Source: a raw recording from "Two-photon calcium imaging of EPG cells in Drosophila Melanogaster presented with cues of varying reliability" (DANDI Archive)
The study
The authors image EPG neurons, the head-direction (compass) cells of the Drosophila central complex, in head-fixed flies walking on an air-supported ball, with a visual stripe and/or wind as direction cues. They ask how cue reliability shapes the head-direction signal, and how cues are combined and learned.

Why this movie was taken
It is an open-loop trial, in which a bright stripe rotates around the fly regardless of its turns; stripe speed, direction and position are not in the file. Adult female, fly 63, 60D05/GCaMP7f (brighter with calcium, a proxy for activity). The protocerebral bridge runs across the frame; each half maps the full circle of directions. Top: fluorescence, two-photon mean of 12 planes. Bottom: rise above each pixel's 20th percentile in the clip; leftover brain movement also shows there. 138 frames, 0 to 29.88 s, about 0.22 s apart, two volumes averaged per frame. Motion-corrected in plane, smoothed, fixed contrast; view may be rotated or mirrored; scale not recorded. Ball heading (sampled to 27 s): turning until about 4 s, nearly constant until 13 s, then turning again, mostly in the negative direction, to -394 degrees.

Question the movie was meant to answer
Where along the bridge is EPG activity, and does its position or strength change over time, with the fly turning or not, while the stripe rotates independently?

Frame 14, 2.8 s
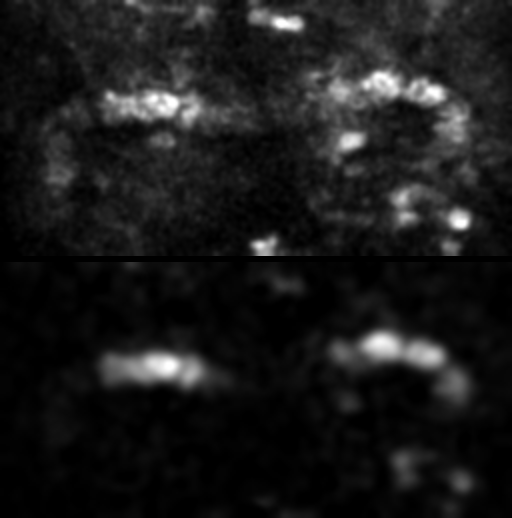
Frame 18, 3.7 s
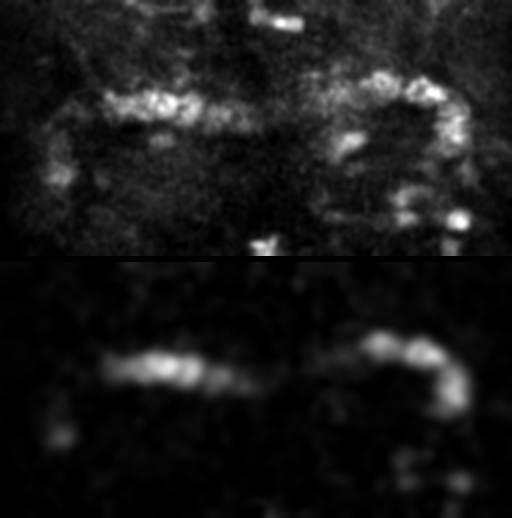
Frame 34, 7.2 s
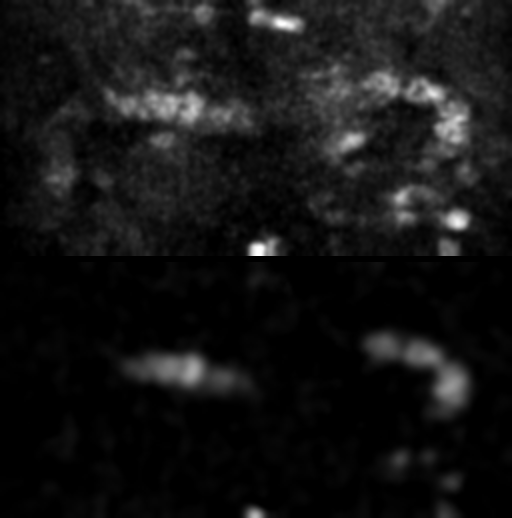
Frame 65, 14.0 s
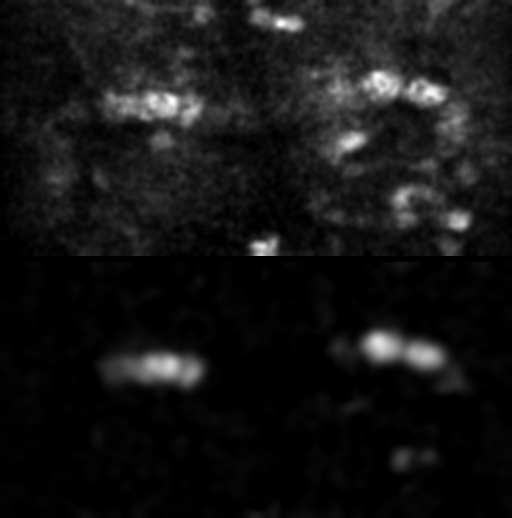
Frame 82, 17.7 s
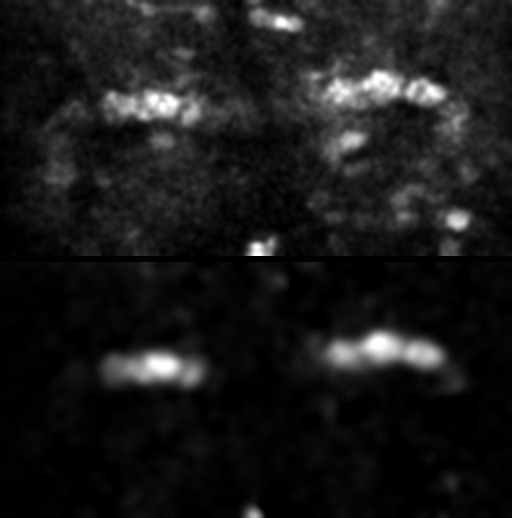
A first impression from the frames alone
The bump's shape late in a dwell seems to predict its route: a trimmed trailing edge precedes a forward wrap, while a bump broad on both flanks precedes a reversal or hop. Seen: late in the dwells at 3.7, 7.2 and 26.4 s the inner glomerulus of the bent arm is dim, the bend is strong, and activity then passes through the bend and the midline end of the first arm (4.1, about 8 and 27.3 s). At 15.3 s and 22.9 to 23.1 s, and more weakly at 18.8 s, that inner glomerulus is lit together with the bend. The next change of site is then a reversal (15 to 16 s) or an unresolved, hop-like transition (19.6 and 23.3 s). Inference: a bump that lags its visual drive keeps its trailing flank. When the drive gets about half a circle ahead, the ring is closer to the new site by the backward route, so it slips or hops. Ring-attractor theory allows both a sliding and a jumping regime, so the bump's shape just beforehand could show which one the ring is in. There are only about six cycles, and the broad shape is also seen just after arrival (2.8 and 17.9 s), so timing within the dwell matters.

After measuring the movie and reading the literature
Compass bump's flank lights just before switching back
In one fly watching a rotating stripe, one patch of the brain's compass lit about half a second before all 3 backward or jump-like switches and stayed dim before 4 forward ones, which is probably the first moment of the switch rather than a forecast and was not seen in a second fly.

The tests that would settle this, conditioning on logged stripe phase, using unaveraged volumes, and pooling all open-loop blocks, could not be run. The one test possible in another fly came out against the claim.

Seen: the compass bump steps between two sites about half a ring apart every 3.8 s, close to one turn of a 90 deg/s stripe. Of eight mid-bridge exits, seven are usable. Judged from the left arm alone, four slide forward, one reverses (15.8 s) and two collapse and re-form (19.6, 23.3 s). One inner right-arm glomerulus, 0.44 s before the switch, is at 0.81, 0.58 and 0.46 of core peak in the three non-forward exits and 0.01-0.22 in the four forward ones: 7 of 7. Motion and cell-body controls do not account for it.

Against a forecast: at 0.87 s before the switch the groups overlap, and aligned to core decline one hop falls below all forward exits. The flank is not a retained trailing edge: it goes dark and re-lights in both hops. Before the reversal the bend is weak, so that bump is not broad on both flanks. The left-arm counterpart shows nothing early in the hops. In fly 68, seven reversals or hops and five forward moves are not separated, although that window was long for its faster cycle. A pooled p of 0.02 became 0.37 after stratifying by fly.

Against my own reading, that the flank is simply the start of the switch: at 0.65 s before, two of three non-forward exits already have a bright flank while the core is at 0.92 or more, and in the same fly's slow movie the lead is longer. A short true lead is not excluded.

Untested: cause. Forward distance to the next site is 229 deg for the reversal, 193 and 176 for the hops, 126-163 for three forward exits, as a shortest-way rule would give, but a dim forward exit has about 178. Turning, arousal and time in the session are confounded with route.

The 12-plane mean, two-volume averaging (0.22 s frames) and slow indicator could turn a fast slide into an apparent hop, and make a lead of one or two frames uncertain. The excerpt is 30 s.

Nearest opened paper: a bridge model with sliding and jumping regimes (PMC5306390). What is left as new is the flank-route association in this one fly. The source passages I read do not report it; Extended Data Fig. 7 (bottom) was not seen.

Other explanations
(a) Late bump shape truly forecasts the route before the bump commits: about 12%. For: 7 of 7 exits from -0.44 s; flank leads core decline in 2 of 3; agrees in 2 of 2 exits of the same fly's second movie. Against: overlap at -0.87 s; not in fly 68 (7 v 5); no left-arm counterpart in the hops; route and flank share glomeruli.
(b) Turning or arousal sets the route and the flank: about 10%. For: 3 of 3 non-forward exits follow the resumption of turning at 13 s. Against: the 27.1 s forward exit also occurs while turning. Heading is 1 Hz, so untested.
(c) Slow change in the cue-to-compass offset: about 8%. Order reversal, hop, hop, forward is monotonic in time; time and route are confounded.
(d) Imaging artefact: about 5%. The 12-plane mean mixes depths, and R3 lies over other tissue; two-volume averaging gives 0.22 s frames, so the 0.2-0.4 s lead is 1-2 frames; GCaMP7f decay could blur a fast slide into a 'hop'. Motion and cell-body controls do not show it as the cause of the R3 rise, but unaveraged, plane-by-plane data were not available.

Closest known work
Nearest opened: PMC5306390 (passages), a spiking model of the bridge. Same: the bump slides when a stimulus moves slowly and jumps when it moves rapidly; its abstract lists sliding or jumping among observed ring-attractor dynamics. Differs: no bump shape before a transition, no choice of direction around the ring. Left as new: only the flank-route association, 7 of 7 exits in one movie.
PMC12321575 (source, passages): bump sometimes follows a cue shift and sometimes does not; bump width predicts remapping across flies. Differs: minutes-scale, across individuals.
PMC10060160 (passages): mouse head-direction network gain predicts reset speed. Differs: gain not flank, speed not route; gain did not differ between fast and slow resets before the cue.
Not available: PMC4704792, PMC6563498, PMC6578512, PMC7753972 (one of five ids opened an irrelevant paper). Seelig and Jayaraman 2015 and Zhang 1996 are therefore known here only second-hand.

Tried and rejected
Results against the claim: generic test of trailing flank before every large phase shift, AUC 0.54 (main, n 8 v 7) and 0.53 (fly 68, 8 v 12); trailing-minus-leading asymmetry AUC 0.32-0.50 throughout; alignment to core decline only weakly separates (R3 0.35, 0.37, 0.18 vs 0.25, 0.19, 0.21, with one hop below all forward exits).
Result for, rejected: pooled AUC 0.83, p 0.02 over the other movies; mixes flies, and is p 0.37 when flies 68 and 66 are stratified.
Result against my own reading: flank precedes core decline in 2 of 3 non-forward exits, and by longer in the slow movie.
Not run: test conditioned on stripe phase (not in file), unaveraged volumes, all open-loop blocks (not supplied), closed-loop control (not opened). Searches found no paper linking pre-switch bump shape to route.

